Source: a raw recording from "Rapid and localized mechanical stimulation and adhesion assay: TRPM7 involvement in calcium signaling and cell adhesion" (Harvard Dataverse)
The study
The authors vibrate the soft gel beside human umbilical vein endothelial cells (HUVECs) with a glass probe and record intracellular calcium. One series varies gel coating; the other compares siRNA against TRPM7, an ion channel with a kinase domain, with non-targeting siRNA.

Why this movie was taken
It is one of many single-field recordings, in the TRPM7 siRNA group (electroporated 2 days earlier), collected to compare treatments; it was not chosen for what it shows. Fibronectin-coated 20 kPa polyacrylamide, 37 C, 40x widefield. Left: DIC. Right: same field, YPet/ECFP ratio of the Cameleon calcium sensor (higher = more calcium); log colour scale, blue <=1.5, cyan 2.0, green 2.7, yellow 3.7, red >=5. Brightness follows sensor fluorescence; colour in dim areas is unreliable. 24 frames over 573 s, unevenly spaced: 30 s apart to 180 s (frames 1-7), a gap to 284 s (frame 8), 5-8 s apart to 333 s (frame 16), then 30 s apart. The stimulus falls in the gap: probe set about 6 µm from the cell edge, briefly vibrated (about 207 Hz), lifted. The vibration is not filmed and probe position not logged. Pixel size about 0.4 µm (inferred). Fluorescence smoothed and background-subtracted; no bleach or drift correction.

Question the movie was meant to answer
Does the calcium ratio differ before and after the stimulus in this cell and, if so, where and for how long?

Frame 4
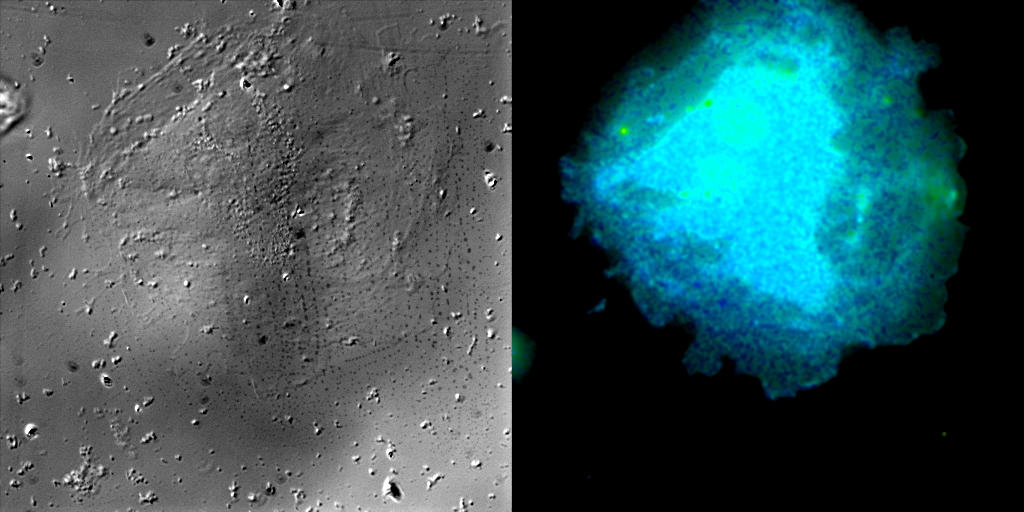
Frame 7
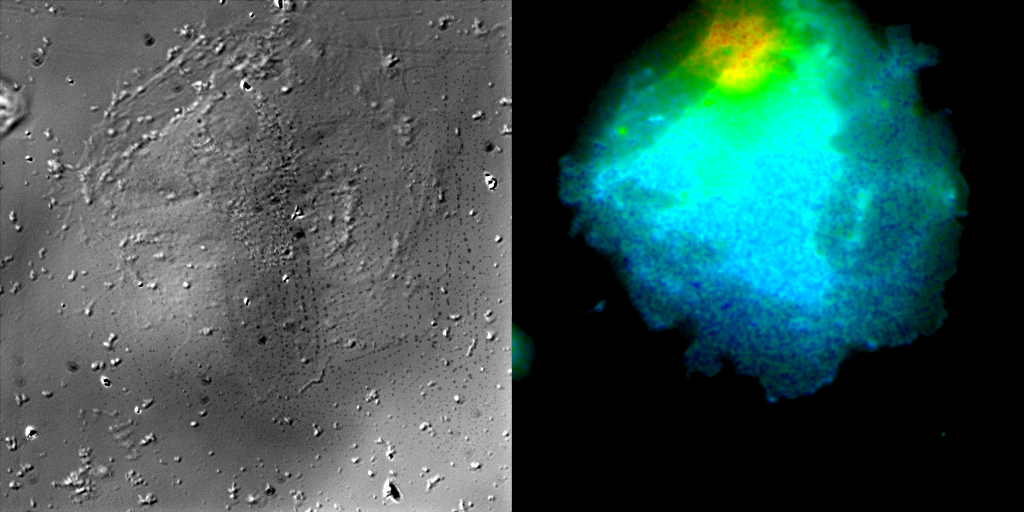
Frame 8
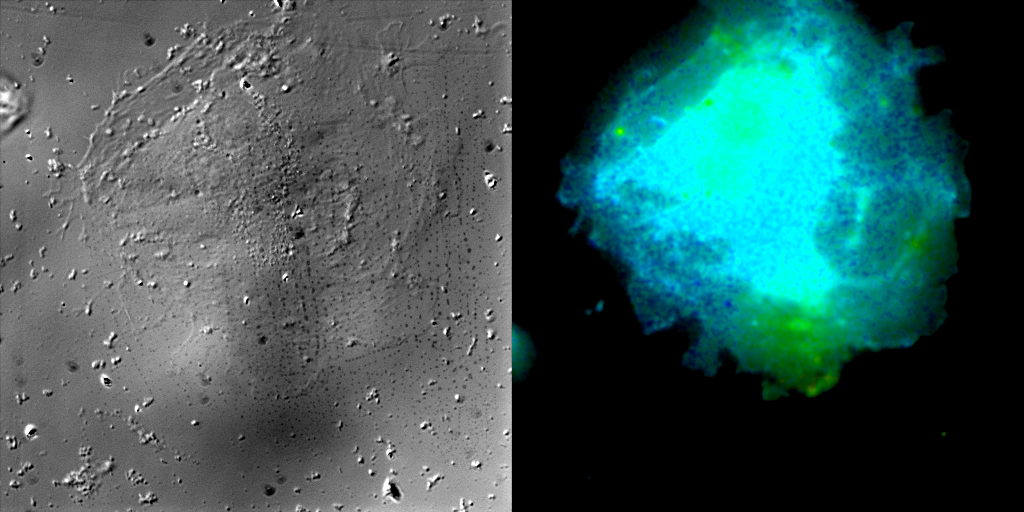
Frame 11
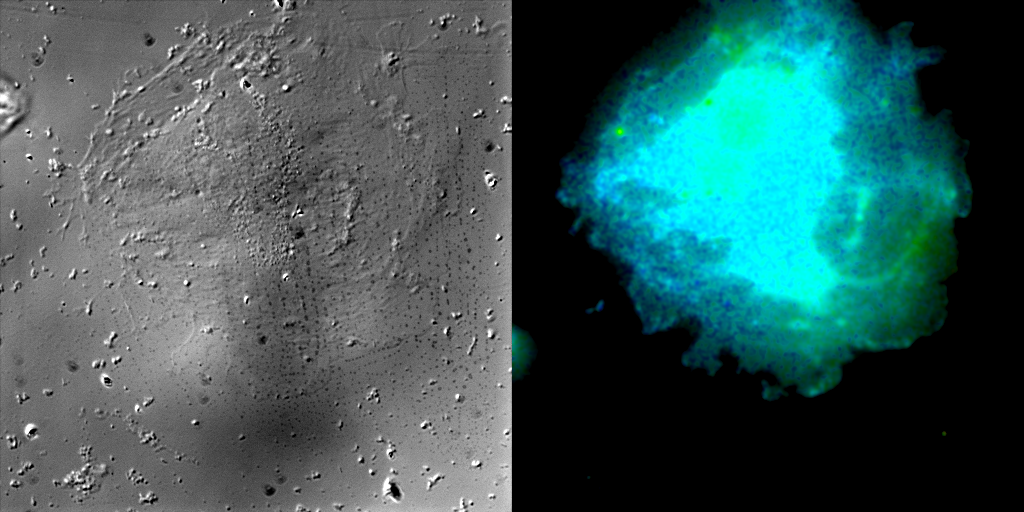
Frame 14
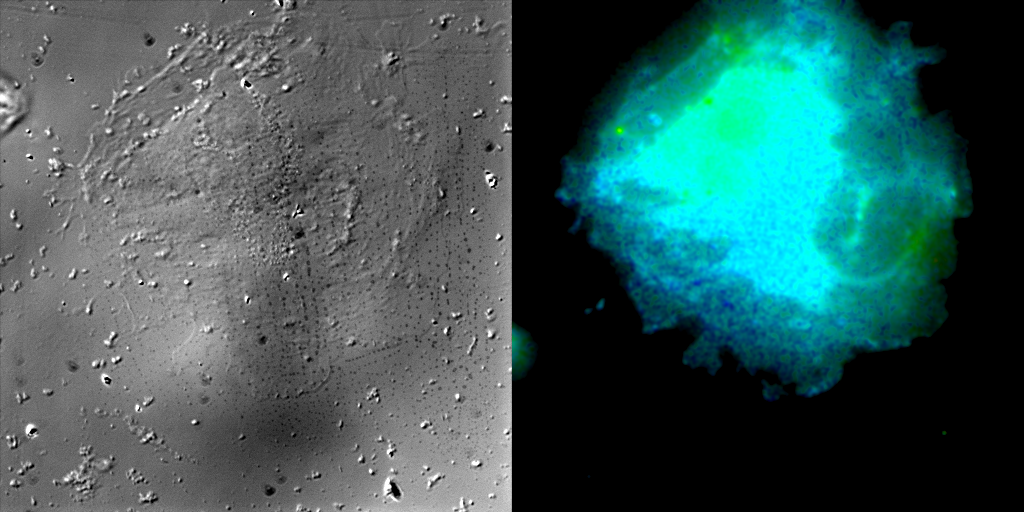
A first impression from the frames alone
The far lamella has a local calcium rise in the first post-vibration frame, and it clears without reaching the body. Frames: the lamella is at baseline (about 1.9) at 180 s by the schedule. It reads about 2.6, with 3 or more at its edge, at 284 s, then falls steadily to near baseline by about 318 s while the body changes by only a few percent. The edge facing the moved particles is the part that rises. Established: HUVECs with intact mechanotransduction often give a wider response, and ER release commonly amplifies entry. Inference: the cell may still sense the substrate at its margin but fail to convert this into a cell-wide release. That would be an entry-only response, which reduced TRPM7 might or might not cause. Onset is hidden in the gap and the cell is spontaneously active, so attribution is not secure.

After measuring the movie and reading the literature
Edge nearest the probe lights up, then fades
After the gel beside this blood-vessel cell was vibrated, calcium was raised mainly in the cell edge facing the disturbed gel and faded within about 40 seconds; two of two control cells also responded locally, so nothing here points to the TRPM7 knockdown.

The cause cannot be tested directly: the vibration is not filmed, the onset lies in a 104 s gap and no sham recording was opened. What is seen is one event in one cell. The lower lamella is flat at 1.88 and reads 1.86 in the last frame before the gap. It reads 2.53 in the first frame after it, 2.71 at the outer edge, and falls with a time constant of 13.5 s to 1.94 by 318 s. The lamella to its left does not move. The first reader's 'without reaching the body' is too strong: the rise grades inward, from +39% near the edge to +14% about 100 px in and +2% at the centre. A second spot on the right lamella lasts through frame 14.

Was it the vibration? This cell is restless: it has local rises at the left, right and top margins before the stimulus and at the lower right in the last frame. DIC gives an independent marker. The gel was most rearranged opposite exactly the margin sector that rose most, the best match of 36 rotations, and that sector exceeded +15% only in frames 8-10. I put an evoked response at 88%. The marker is less convincing elsewhere: among three other responding cells the offset is 20, 30 and 150 degrees, so it fails in one.

Does it say anything about TRPM7? These movies give no support. Three of five other cells show a local rise in the first post-stimulus frame. Both non-targeting cells stay local; the one responding TRPM7 companion spreads through the cell; two TRPM7 cells do not respond. Six cells cannot test a group effect in either direction. The paper verified the knockdown with one blot, giving expression 'inhibited to 74%'.

The source paper describes this kind of response as typical: a transient rise near the probe, weaker farther away. The laboratory's earlier paper separated local from global responses and showed that emptying stores or blocking phospholipase C leaves mostly local ones. TRPM7 has been linked to force-evoked store release in stem cells. So entry without cell-wide release is an established idea for this system, and this recording does not test it: there is no calcium-free medium and no store block. Projection or averaging did not make the signal, and the shadow, which persists, did not either.

Seen: a local, fading rise facing disturbed gel. Inferred: that vibration caused it. Untested: the calcium source and any role of TRPM7. The finding is real and ordinary. Blind scoring of spread across all recordings, with sham probe placement, would settle the open part.

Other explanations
1. A spontaneous local event that fell in the first post-gap frame (about 10%). For: four other local rises in this cell without stimulus, at the left edge (frame 1), right edge (frames 2-6, ROI to 2.43), top (frame 7, 3.47) and lower right (frame 24, sector +12%). Against: none was in the facing sector before the gap, and place matches the disturbed gel. Rough inference: about four onsets in seven filmed minutes, times the share of margin facing the probe, gives a few per cent.
2. Optical artefact of shadow, focus or background (about 2%). Against: shadow stays, signal decays; neighbouring lamella unchanged; no field shift.
3. A separate question, why it stayed local: failure of store release because TRPM7 is reduced (about 5%). For: TRPM7 supports force-induced ER release in human mesenchymal stem cells (PMC4337650). Against: 2 of 2 non-targeting cells are also local (far/near 0.11, 0.15), while the only other responding TRPM7 cell spread (0.48).
4. The right lamella spot may be evoked or spontaneous: undecided; it adjoins the site active in frames 2-6.

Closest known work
PMC4422584 (opened): nearest. Same cells, gel, probe and siRNA; the same local transient is called typical. It does not quantify spread.
PMC3203865 (opened): same laboratory, HUVECs on gels with an earlier sideways-vibrating probe. Defines global and local responses (80% and 20% of controls). Thapsigargin, U73122, gadolinium and ML-7 each gave mostly local responses; EGTA abolished most. It already contains the entry-versus-store reading. Differs: probe 13 um from the cell and 25 um deep, no TRPM7 knockdown.
PMC4337650 (opened): TRPM7 mediates force-induced ER calcium release in human mesenchymal stem cells pulled with laser tweezers.
PMC6685976 (opened in part): local Piezo1 flickers from traction without external force; relevant to the spontaneous margin events.
Left as new: only the numbers for this cell, namely the decay time, the inward gradient and the match to the disturbed gel.

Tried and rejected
Locating the probe by the single largest DIC change point: it landed near the image border; replaced by sector averages within 100 px of the cell. In D1-C3 the whole DIC field changed, so its contact direction is unreliable. The 2011 global/local ratio for the main movie (far/near 0.45) is just under its 0.5 cut-off but inflated because the far third contains the frame 7 event; the middle third is 0.21 of the near third. Decay fits for other cells (4.5 s NT C10, 76 s NT C9, 81 s TRPM7 D1-C6) use uneven sampling and are rough. Extrapolating decay back to onset gives no onset time and was dropped. Separate ECFP and YPet traces cannot be recovered from the coloured display.

